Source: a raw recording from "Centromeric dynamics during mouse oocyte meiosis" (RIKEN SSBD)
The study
A collection of confocal time-lapses of mouse oocytes in meiosis, on SUMO, PIAS ligases, Sgo2 and PP2A at centromeres, and on centromeric cohesion.

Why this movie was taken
It is one of several recordings of oocytes expressing mEGFP-PIAS1(dn), the dominant-negative C350S form of this SUMO ligase; others in the set express mEGFP-PIAS1. It was not chosen for what it shows and may be uneventful. Left panel: fluorescence, green for the mEGFP fusion and magenta for H2B-mCherry (chromosomes), a maximum projection of 10 planes 2.7 µm apart, so depth is lost. Right panel: transmitted light, middle plane only. 0.094 µm per pixel, field 30 µm, so the field may not hold the whole oocyte. 105 frames, about 9.46 min apart, 0 to 983.4 min; 7 are missing and black. The stage at the first frame is not recorded. Whole-field jumps are probably microscope re-centring. Images are smoothed, gamma 0.8, with one fixed contrast per channel; a weak channel can show mostly background, and bleaching is uncorrected.

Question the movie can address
Where is the PIAS1(dn) fusion over time, and what do the chromosomes do in an oocyte expressing it?

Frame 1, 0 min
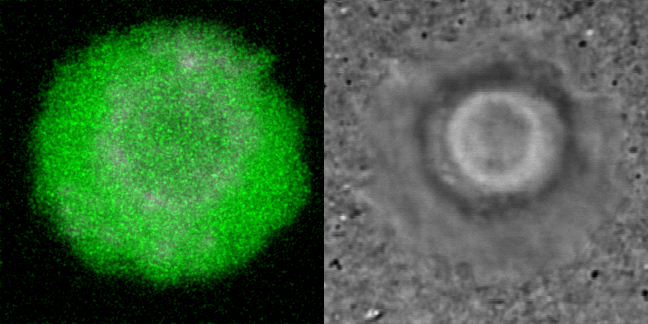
This is a mouse oocyte still arrested in prophase I, with its nucleus, the germinal vesicle, intact. The nucleus is about 25 µm across and nearly fills the field, so most of the cytoplasm lies outside it. In transmitted light it is a smooth zone in granular cytoplasm, enclosing one large round nucleolus about 10 µm wide.

Arrest normally ends when CDK1 activity rises: the envelope breaks down, the bivalents condense, and a spindle aligns them. Separase then cleaves cohesin along the arms, while Sgo2-PP2A protects centromeric cohesin so that sister chromatids stay together until meiosis II. PIAS1 is a SUMO E3 ligase. The C350S mutant should lack ligase activity and may compete with the endogenous enzyme, so the experiment asks whether SUMOylation matters for centromeres and chromosome behaviour.

At present the mEGFP-PIAS1(dn) fusion is concentrated throughout the nucleoplasm, while the cytoplasm is almost dark, so import is working and the envelope is holding it in. Signal is lower over the nucleolus, which probably excludes the fusion; the projection adds nucleoplasm above and below it. H2B-mCherry is weak, marking diffuse patches and a partial rim around the nucleolus. That suggests uncondensed chromatin gathered there, as in fully grown oocytes. No centromeric foci of the fusion stand out.

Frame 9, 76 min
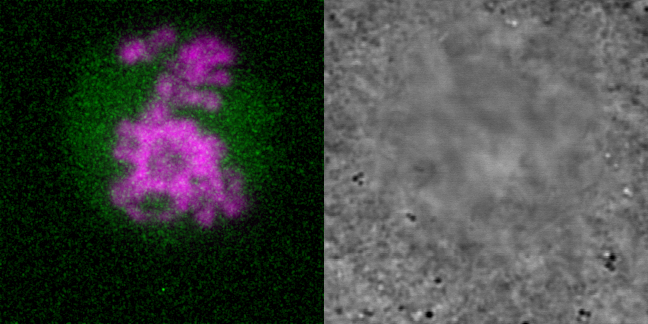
The oocyte has resumed meiosis: its germinal vesicle broke down between 66 and 76 min. Until 66 min the envelope still held the fusion in, although by then the chromatin around the nucleolus had become more sharply clumped, a sign that condensation was starting. Within the next ten minutes the nucleolus vanished, the nuclear boundary was lost and mEGFP-PIAS1(dn) fell to a faint haze. Rising CDK1 activity probably drove all three. The loss of signal is best explained by escape and dilution: in a typical 75–80 µm oocyte, the cytoplasm is roughly 30 times the volume of this nucleus, so degradation is not needed. The haze lingers in the granule-poor former nuclear area, suggesting incomplete mixing.

H2B-mCherry now marks bright, thick chromosomes, mostly clustered in a ring around a hollow, probably where the nucleolus was, with others trailing to one side. Compaction should concentrate the histone, though loss of the overlapping fusion signal also unmasks it. No distinct centromeric foci of the fusion are visible. Mutant PIAS1 has not prevented breakdown or condensation.

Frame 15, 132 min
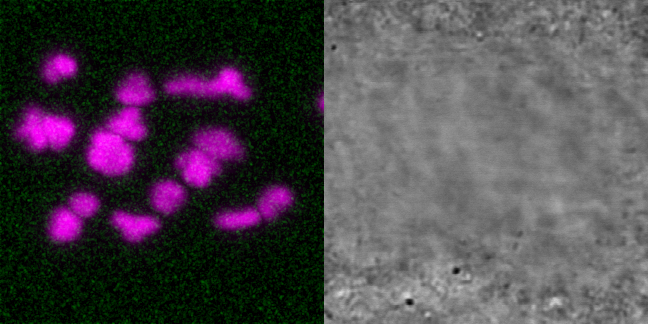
The oocyte is in early prometaphase, and its chromosomes have separated and begun to scatter. The perinucleolar ring is lost within about 20 minutes as H2B-mCherry resolves into thicker, smoother bodies. Roughly 15–16 are distinguishable by 132 min; 20 bivalents are expected, so some probably overlap or lie outside the imaged volume. Condensation continues, but the dispersal, fastest after 104 min, suggests microtubules are now pushing or pulling them. Their spread roughly doubles along one axis, from about 13 to over 26 µm, while the other axis hardly changes. The granule-poor zone widens along the same axis and shows faint streaks, as if a growing microtubule mass were excluding organelles. Some chromosomes look stretched along that axis, though tilt could contribute. Chromosomes normally move outward on such a mass before aligning; spindle bipolarity cannot be judged here.

The mEGFP-PIAS1(dn) haze is gone by 85 min, supporting rapid mixing into the cytoplasm. The fusion shows no clear chromosomal or centromeric enrichment above noise, although a small bound pool could be missed.

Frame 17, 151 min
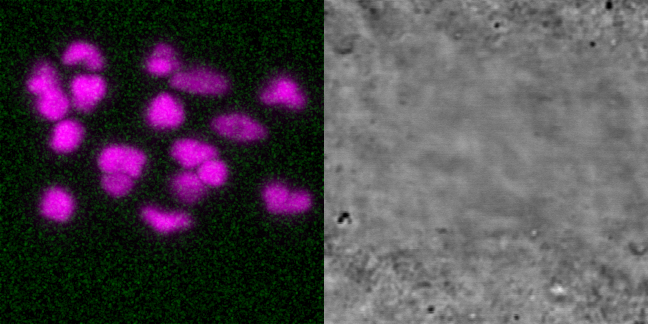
The oocyte stays in prometaphase: its chromosomes have stopped spreading as a group but keep changing places individually. Their long-axis extent holds at about 26 µm, not counting one chromosome at the field edge at 132 min. Neighbours regroup within each ten-minute step: a tight cluster at one end loosens into separate bodies by 151 min, while chromosomes nearer the middle come to overlap. Shifts of a few micrometres in different directions cannot be re-centring alone. They probably reflect microtubules and motors acting on each chromosome, including unstable early kinetochore attachments, though rotation of the whole array could contribute.

About 17–18 H2B-mCherry bodies are now distinguishable, closer to 20 bivalents as overlaps clear. No plate or shared orientation has formed, but mouse oocytes normally need hours to biorient their chromosomes, so this is no evidence of a mutant effect. The granule-poor zone persists around them, consistent with a continuing microtubule mass. mEGFP-PIAS1(dn) remains undetectable on chromosomes.

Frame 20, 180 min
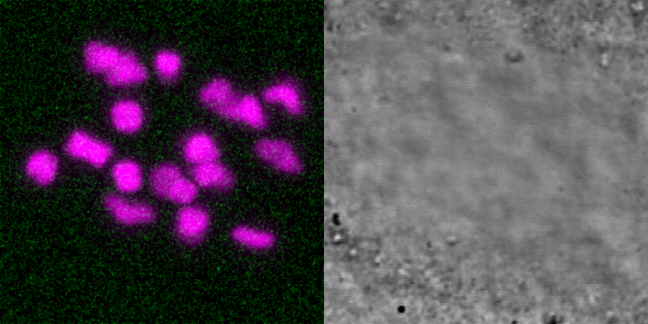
The oocyte is still in prometaphase, and its chromosomes and microtubule mass have mostly turned together. Chromosomes at the periphery swing in the same direction around the group's centre, by very roughly 20° over 29 minutes, and the granule-poor zone tilts with them. This strengthens the rotation suggested at 151 min and fits chromosomes held in one microtubule structure, although the whole oocyte may have rolled. Individual movement continues on top of it: some bivalents shift relative to their neighbours by a few micrometres in the last ten minutes.

The array neither spreads nor gathers, staying near 25–26 µm long, with about 18 H2B-mCherry bodies distinguishable. Several elongated bivalents now lie roughly parallel to the tilted clear zone. They are probably being stretched along an emerging spindle axis, but the rounder ones may be end-on or not under tension, so biorientation is unproven. There is no plate yet, and mEGFP-PIAS1(dn) is still not detectable on chromosomes.

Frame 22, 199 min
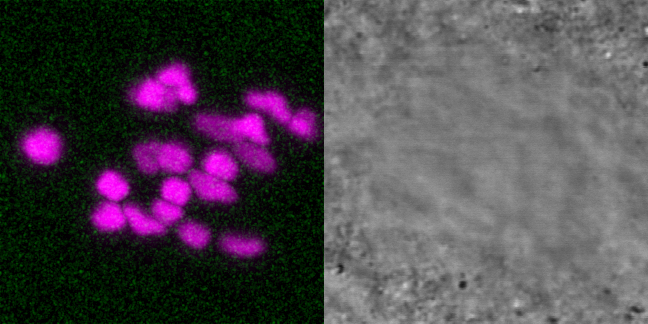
The oocyte is still in prometaphase, but its chromosomes are beginning to draw together unevenly, leaving one bivalent behind. Apart from that one, the group shortens from about 25 to 21 µm along its length between 180 and 199 min, mostly in the last ten minutes. At least one peripheral chromosome seems to move inward by about 5 µm, although identities are uncertain over such long steps. The outlier sits roughly 7 µm from its nearest neighbour. It may be held near a forming pole or not yet captured for congression; nothing here distinguishes these, and a laggard at this stage is not evidence of a mutant effect.

Five or six elongated bivalents now share a similar tilt, running roughly parallel to faint streaks in the clear zone. This strengthens the idea of an emerging spindle axis, but there is no plate. About 19–20 H2B-mCherry bodies can be distinguished, close to the full 20. mEGFP-PIAS1(dn) remains undetectable on chromosomes.

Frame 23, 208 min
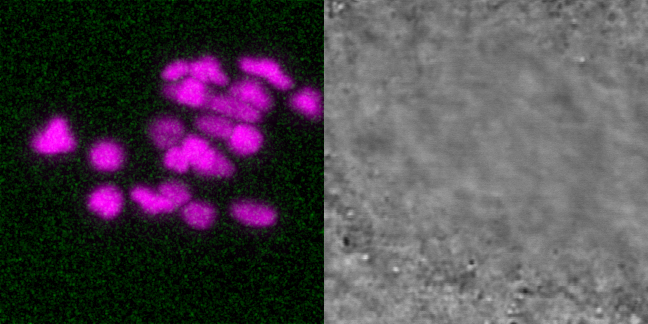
The oocyte is still in prometaphase, and its chromosomes are rearranging on the microtubule mass without yet forming a plate. After allowing for a shift of about 2 µm shared with the cytoplasmic granules, the group of three or four at one flank has moved inward by roughly 2–3 µm, narrowing the array from about 18 to 16 µm. Its length stays near 21–22 µm, so the lengthwise gathering seen by 199 min has paused.

The outlying bivalent's gap to its nearest neighbour falls from about 7.5 to 5 µm, partly because that neighbour moves outward. The outlier is barely nearer the group's centre, so this is not clear congression. Its change from round to triangular suggests it has turned, perhaps under kinetochore pulling.

Five or six elongated bivalents keep a similar tilt, several now side by side. This fits progress toward biorientation, but rounder bivalents remain scattered around them. mEGFP-PIAS1(dn) is still undetectable on chromosomes.

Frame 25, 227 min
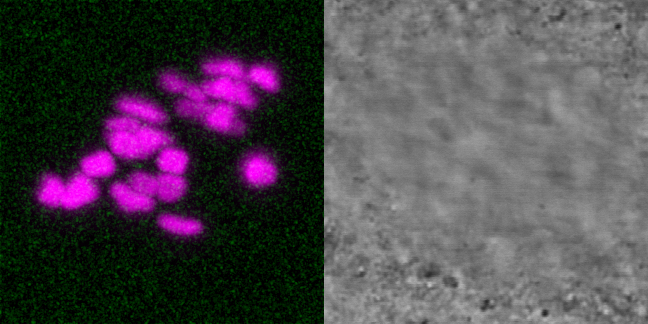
The oocyte is still in prometaphase, but its scattered chromosomes are now gathering into an oblique band, an intermediate on the way to a plate. Excluding two stragglers, the band at 227 min is about 25 µm long and 10–11 µm across, split by a gap into two groups. The former outlying bivalent comes alongside its neighbour by 217 min, and this end then joins a chain leading into the band, so it was not permanently lost. Meanwhile, a round chromosome on the opposite flank becomes isolated as its neighbours move away.

At least five or six stretched bivalents lie side by side, roughly parallel to streaks in the clear zone. This strengthens the case for a spindle axis and probably reflects kinetochore pulling from both poles. However, the band crosses their axis obliquely, at roughly 45°, rather than at a right angle, so this is not a metaphase plate. In other mouse oocytes, chromosomes form an equatorial belt before biorienting; this may be a partial or tilted one. mEGFP-PIAS1(dn) remains undetectable on chromosomes.

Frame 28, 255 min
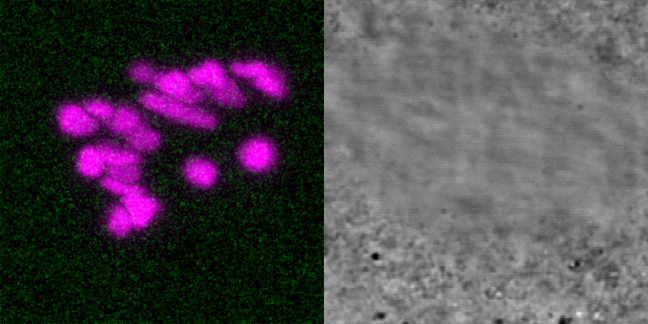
The oocyte is still in prometaphase, and its chromosomes are redistributing rather than tightening into a plate. The oblique band noted at 227 min proves transient: it bends into an open arc with two limbs, one lying across the apparent spindle axis and the other more nearly along it.

A round bivalent leaves the band by 236 min and approaches the one already isolated, their spacing falling from about 8 to 4–5 µm by 246 min. Both remain unstretched inside the arc's open side at 255 min. They may be attached to only one pole, or lie end-on. On the opposite side, the former outlier separates again at 236 min, then is no longer isolated by 255 min. This two-way traffic suggests kinetochore attachments are still being made and lost.

Elsewhere, several bivalents stay stretched parallel to the streaks, so probable bipolar pulling coexists with unaligned chromosomes. The arc could be part of a prometaphase belt, but projection leaves that uncertain. mEGFP-PIAS1(dn) remains undetectable on chromosomes.

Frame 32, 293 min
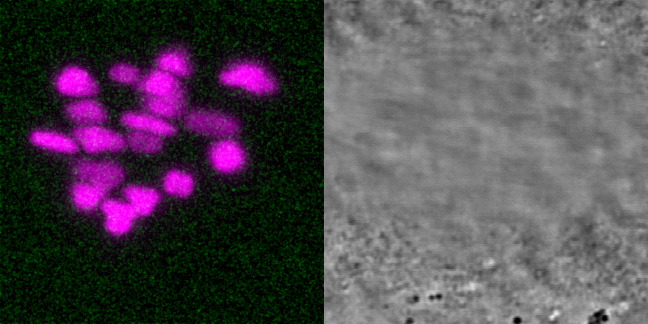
The oocyte is still in prometaphase almost four hours after envelope breakdown, and its chromosomes keep being exchanged between the main array and its edges. The arc breaks up into a broad, loose array, partly hollow inside. This could be a tilted prometaphase belt, but it is not a plate.

One rounded bivalent detaches at one flank by 265 min, and an elongated one stands apart near the opposite end from 274 min. The array lengthens along the apparent spindle axis from about 21 to 26 µm by 284 min, then shortens to 23 µm. The flank bivalent comes back toward its neighbours in that last step, by roughly 4–5 µm, while the opposite one stays separate. Such reversals probably reflect unstable attachments and competing motor forces.

The two round bivalents move apart, then together again, and end nearer the array, still unstretched. Several others remain stretched parallel to the streaks, so probable bipolar pulling persists without collective alignment. Normal prometaphase can last this long, so no mutant effect is implied. mEGFP-PIAS1(dn) remains undetectable on chromosomes.

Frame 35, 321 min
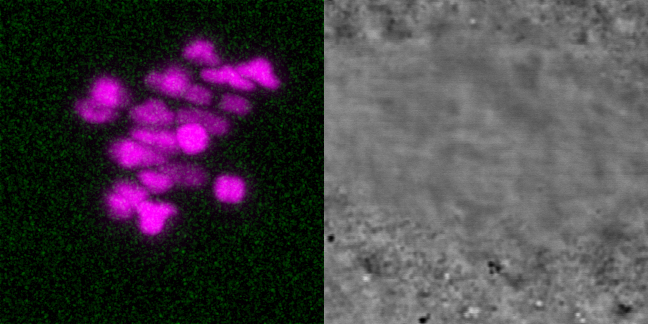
The oocyte is in late prometaphase, and most of its chromosomes have now gathered into a band across the apparent spindle axis. By 312 min the main array has narrowed along that axis from about 19 to 10 µm, and it stays near 10–11 µm at 321 min. Unlike the oblique band at 227 min, this one crosses its stretched, side-by-side bivalents at nearly a right angle. That fits kinetochore forces balancing toward biorientation, although a tilted belt turning edge-on would also narrow the array and hide its hollow.

Alignment is still incomplete. Two chromosomes stay together off one side. Another detaches by 312 min, then touches the band again. Of the two round bivalents, one now overlaps the band, at least in projection, while the other remains apart. The elongated outlier becomes linked to the array at 321 min, mainly because a neighbour seems to extend toward it. These exchanges suggest attachments are still being corrected, just over four hours after breakdown. mEGFP-PIAS1(dn) remains undetectable on chromosomes.

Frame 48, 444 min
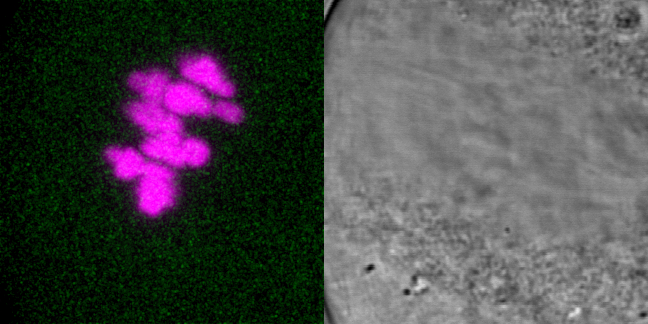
The oocyte is approaching metaphase I: its bivalents have nearly all joined the band across the spindle, though the plate is still ragged. The round bivalent isolated at 321 min still stands apart at 350 min, and none stands alone on that side by 359 min. By then stretched bivalents stack side by side in a core about 6 µm across, while two others flank it. The array is looser again at 407 min, then tightens by 444 min. From 426 min one small body projects from a face of the band, roughly 5 µm from its midline, so alignment is not complete. Turning of a tilted plate could contribute, but chromosomes changing places at its edges suggests attachments are still being corrected. There is no anaphase about six hours after breakdown, which is normal.

The oocyte's edge now appears beyond one end of the clear zone, roughly 10–12 µm from the nearest chromosomes. This may be early spindle migration toward the cortex, but cell movement or re-centring could also reveal it.

mEGFP-PIAS1(dn) is undetectable on chromosomes. The cytoplasmic signal rises by about half over this interval, mostly before the edge enters view, and the space outside is darker. The fusion is probably being synthesised again, although imaging closer to the surface could add to this.

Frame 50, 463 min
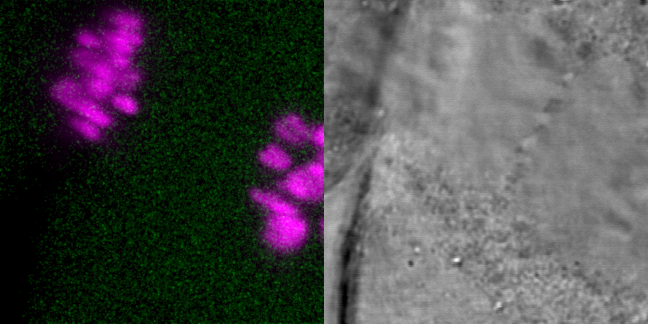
The oocyte has gone through anaphase I: between 454 and 463 min its aligned bivalents split into two well-separated groups, about 6.4 hours after envelope breakdown. APC/C activation presumably freed separase to cleave arm cohesin, letting kinetochore pulling and spindle elongation carry homologues at least 20 µm apart in under ten minutes. At 454 min most bivalents still lie stretched side by side, but one small, dim body sits about 6 µm off the plate's midline, as one did at 444 min. Alignment was therefore probably incomplete when anaphase began. Oocytes respond weakly to a few misaligned chromosomes (PMC3898714). Even so, no laggard or bridge lies between the groups at 463 min.

One group now sits at the cortex, supporting the spindle migration suspected at 444 min. It lies where the surface bulges and the cytoplasmic signal is under half that of the oocyte, so the polar body is probably already protruding. Midway between the groups, a row of granules crosses the axis at right angles and probably marks the spindle midzone or a forming cleavage plane.

Mutant PIAS1 has not blocked homologue separation. The inner group runs off the field, so equal segregation cannot be checked. No chromosomal mEGFP-PIAS1(dn) enrichment appears.

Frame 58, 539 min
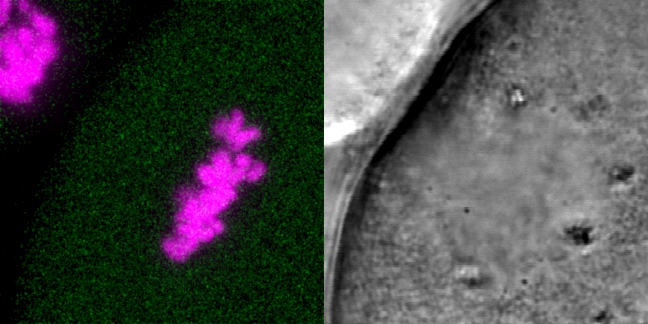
The oocyte has left meiosis I and entered meiosis II directly, with its retained chromosomes gathering into a new band. The retained group is still partly separate at 473 min, packs into one mass about 11–12 µm long by 492 min and stays so through 511 min. Separate bodies emerge again by 530 min and form a ragged band about 15 by 4–5 µm by 539 min, roughly parallel to the cortex. Reassembly of the clear zone into a meiosis II spindle probably drives this.

The mass never refills with mEGFP-PIAS1(dn), which was strongly nuclear at first, so no import-competent nucleus has re-formed. This fits CDK1 recovering without interphase.

The other chromosome set lies beyond the oocyte's edge at 539 min, across a dark gap, so a polar body has been extruded, although a midbody link could persist. V-shaped bodies at the band's end resemble sister chromatids joined at centromeres, and none is obviously scattered. That suggests protected centromeric cohesion, but overlap prevents counting.

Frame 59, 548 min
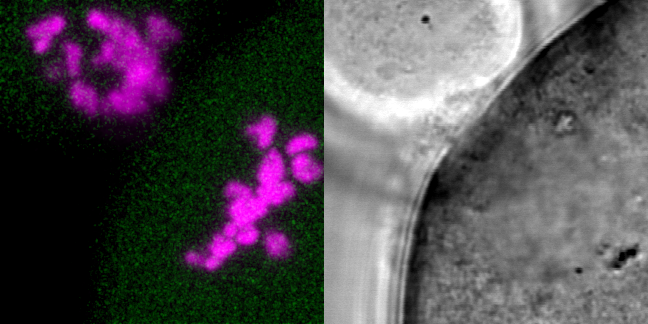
The oocyte is in prometaphase of meiosis II, and its retained chromosomes are loosening from the band seen at 539 min, so that band was not yet a stable plate. Its length stays near 15 µm, but the overall spread across it nearly doubles to about 8 µm. One rounded chromosome stands off the side away from the cortex, and two lie apart near one end. Microtubules are probably repositioning chromosomes individually while attachments are unstable, though spindle tilt could also spread the projection.

The outlying bodies are compact, and the smaller ones are not clearly paired. They could be joined sister chromatids, so scatter alone is not evidence of lost cohesion, and overlap still prevents a count.

More of the polar body is now visible. Its chromosomes form a loose, still-condensed ring with no nucleus refilled by mEGFP-PIAS1(dn). Its cytoplasm carries a weaker signal than the oocyte's, roughly two-thirds as strong, consistent with some inherited fusion in a smaller cell, though depth and autofluorescence may contribute. No chromosomal enrichment is evident in either cell.

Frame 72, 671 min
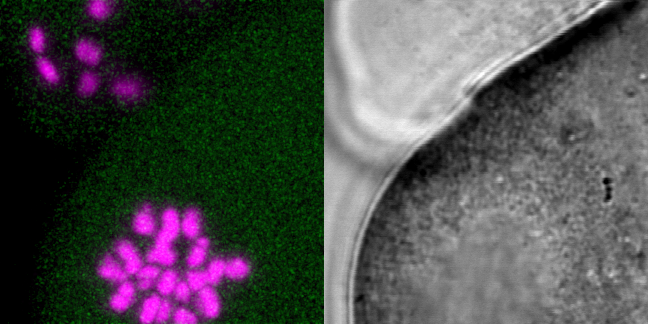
The oocyte is assembling a meiosis II array: its retained chromosomes scatter, then gather into a rosette that resembles a plate seen from one pole. At 567 min they span at least 18 µm, with two bodies well apart from the rest. These stragglers rejoin by about 605 min, and the whole group measures roughly 14 by 11 µm at 634 min. Neighbours still change places through 671 min, but the group stays compact, within a rounded clear zone that fits an end-on spindle. Congression plus spindle turning is likely; tilt probably contributed to the broadening at 548 min. Without depth, a metaphase II plate is unproven.

At least 17 or 18 H2B-mCherry bodies are distinguishable at 671 min, some cut by the field edge. Several are two-lobed or V-shaped through the interval, as expected for joined sister chromatids. This favours preserved centromeric cohesion, as widespread loss should give about 40 single chromatids, although some could hide behind one another in the projection.

The polar body's chromosomes disperse but stay condensed. The oocyte's cytoplasmic mEGFP-PIAS1(dn) signal rises by about a fifth while the polar body's hardly changes. That fits continued synthesis in the oocyte better than a change in imaging. The fusion shows no chromosomal enrichment.

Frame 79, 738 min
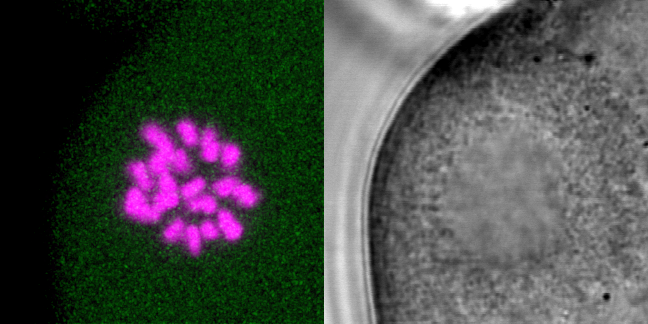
The oocyte holds its retained chromosomes in a compact meiosis II rosette, most likely a metaphase plate viewed end-on. With the whole group in view, it stays about 12–14 µm across from 690 to 738 min, centred on a similarly broad, rounded clear zone. That match, and the outward-pointing chromosomes at the rim, strengthen the end-on spindle reading, although depth is still lost. Neighbours meet and part and gaps open and close, probably through microtubule forces, but none escapes.

About 19–20 H2B-mCherry bodies are distinguishable at 738 min, near the 20 expected if sisters remain joined. Overlap limits the count, but there is no sign of widespread separation into single chromatids. With no anaphase about 4.6 hours after the first, the oocyte is probably in metaphase II arrest, which Emi2 normally maintains by inhibiting APC/C (PMC11811201).

The polar body's chromosomes leave view, so their fate is unknown. The cytoplasmic mEGFP-PIAS1(dn) signal keeps rising in the oocyte, by about 15% since 671 min, yet the chromosomes take up none that can be detected. A chromosome-binding pool should become easier to see as the fusion accumulates.

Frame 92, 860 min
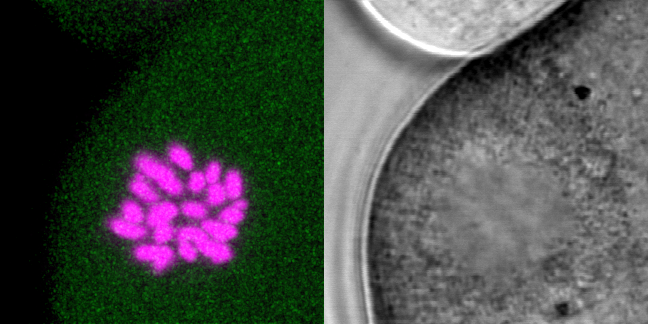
The oocyte continues to hold its chromosomes in meiosis II, about 6.7 hours after anaphase I, which strengthens the case for metaphase II arrest. The rosette stays about 12–14 µm across over its clear zone, with no chromosome escaping. After 775 min neighbours mostly keep their places: one long body at the rim, perhaps two chromosomes end to end, remains recognisable to 860 min. Others tilt, touch and part, and a gap across the middle at 823 min is largely closed by 860 min. This fits attached chromosomes jostled by a dynamic spindle, rather than ongoing congression.

About 20 H2B-mCherry bodies are distinguishable at 823 min, as expected for paired sisters. The count alone is not proof, because in an end-on projection chromatids parted along the spindle axis could overlap. Still, prematurely separated chromatids would be unlikely to stay this ordered for so long, so cohesion probably persists.

The polar body's chromatin only briefly enters view, too little to judge. The cytoplasmic mEGFP-PIAS1(dn) signal slows its rise and levels off by about 830 min, as if synthesis, loss and bleaching now balance. The fusion remains undetectable on chromosomes.

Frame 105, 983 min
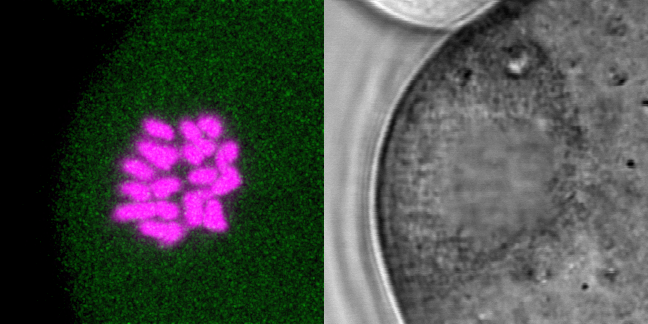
The oocyte still holds its chromosomes in meiosis II at the last frame, about 8.7 hours after anaphase I, as expected for metaphase II arrest. The rosette turns about 14° as a group in one ten-minute step, between 898 and 908 min. The polar body's contact point and the nearby cortex change direction by only a degree or two, so the spindle probably rolls about its long axis inside the oocyte, rather than the whole cell turning. The rosette then settles into two loose columns with a shifting gap between them, staying about 12–14 µm across. Recognisable neighbours keep their order, and none escapes. The chromosomes stay about 5 µm from the cortex; an end-on view there means the spindle lies parallel to the surface, as in other arrested mouse oocytes (PMC8448345).

About 17–20 H2B-mCherry bodies are distinguishable, consistent with cohesion persisting between sisters, though overlap prevents proof. The cytoplasmic mEGFP-PIAS1(dn) signal stays level, with none concentrated on the chromosomes. In two sibling recordings the wild-type fusion does brighten on late chromosomes, so the mutant may have lost that binding. This oocyte completed meiosis I, but subtler effects or weak inhibition of endogenous PIAS1 cannot be excluded.

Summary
The oocyte leaves prophase I arrest, separates homologues and stops again in meiosis II. At 0 min its intact germinal vesicle concentrates mEGFP-PIAS1(dn) by nuclear import. Between 66 and 76 min the envelope breaks down, probably driven by CDK1; the fusion disperses into the much larger cytoplasm and the chromosomes condense. They scatter on a presumed microtubule mass by 132 min, then spend hours exchanging places (199, 293 min) as kinetochore attachments are probably made and corrected. Most form a band across the spindle axis by 312–321 min, refined into a ragged plate by 444 min.

Anaphase I falls between 454 and 463 min, as expected once separase cleaves arm cohesin. The polar body is probably protruding by 463 min and is clear by 539 min, and no import-competent nucleus re-forms in between. The retained chromosomes loosen at 548 min, scatter, and then gather into a rosette by about 634 min. It persists to 983 min, most likely as a metaphase II plate seen end-on, with sisters probably still joined. Meanwhile the cytoplasmic fusion signal climbs steadily, levelling off near 830 min.

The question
The movie answers this partly. Before breakdown the fusion fills the nucleoplasm, with less signal over the nucleolus. From 85 min onward it is never brighter on the chromosomes than beside them, to within about a tenth, and forms no foci, even as the cytoplasmic signal rises; a small bound pool could lie below noise. Two other oocytes with the mutant fusion behave the same way. In two sibling oocytes, wild-type mEGFP-PIAS1 follows the chromatin in the germinal vesicle and late in the recording is about 1.5–2 times brighter on the chromosomes than around them, in patches or foci. The C350S change therefore probably weakens chromosome binding, though expression and contrast differ between recordings.

The chromosomes condense, congress slowly, separate at anaphase I about 6.4 hours after breakdown and stay ordered in meiosis II, with about 17–20 bodies at 983 min. This argues against widespread loss of centromeric cohesion. Another mutant oocyte separates homologues after about 7 hours and one wild-type oocyte after about 7.5, so no clear delay is seen. Equal segregation, and any subtler effect of the mutant, cannot be judged without more oocytes, centromere markers or a measure of SUMOylation.

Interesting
1. The oocyte probably enters anaphase I with a chromosome out of line: a small body projects from one face of the plate from 426 to 454 min, about 5–6 µm from its midline. Mouse oocytes respond weakly to a few misaligned chromosomes (PMC3898714). Confidence is moderate, because the body's identity is uncertain between frames and it could align in the unseen interval. Faster 3D imaging with kinetochore and Mad2 markers would test this.

2. The cytoplasmic signal in the mEGFP channel roughly triples on the display scale between 85 and 830 min. From 548 to about 740 min it rises in the oocyte while staying nearly flat in the polar body. Continued synthesis of the fusion in the oocyte is the likeliest cause, since a change in depth or illumination should affect both. Confidence is moderate. Whole-oocyte measurements at matched depth, unexpressing controls and cycloheximide would test it.

3. The rosette turns about 14° between 898 and 908 min while its neighbours keep their order. The polar body contact and cortex hardly turn, so the spindle probably rolls about its long axis within the oocyte. I am fairly confident of the rotation, less so of what drives it. Tracking tubulin and cortical actin in 3D would show whether spindle or cortical forces are responsible.

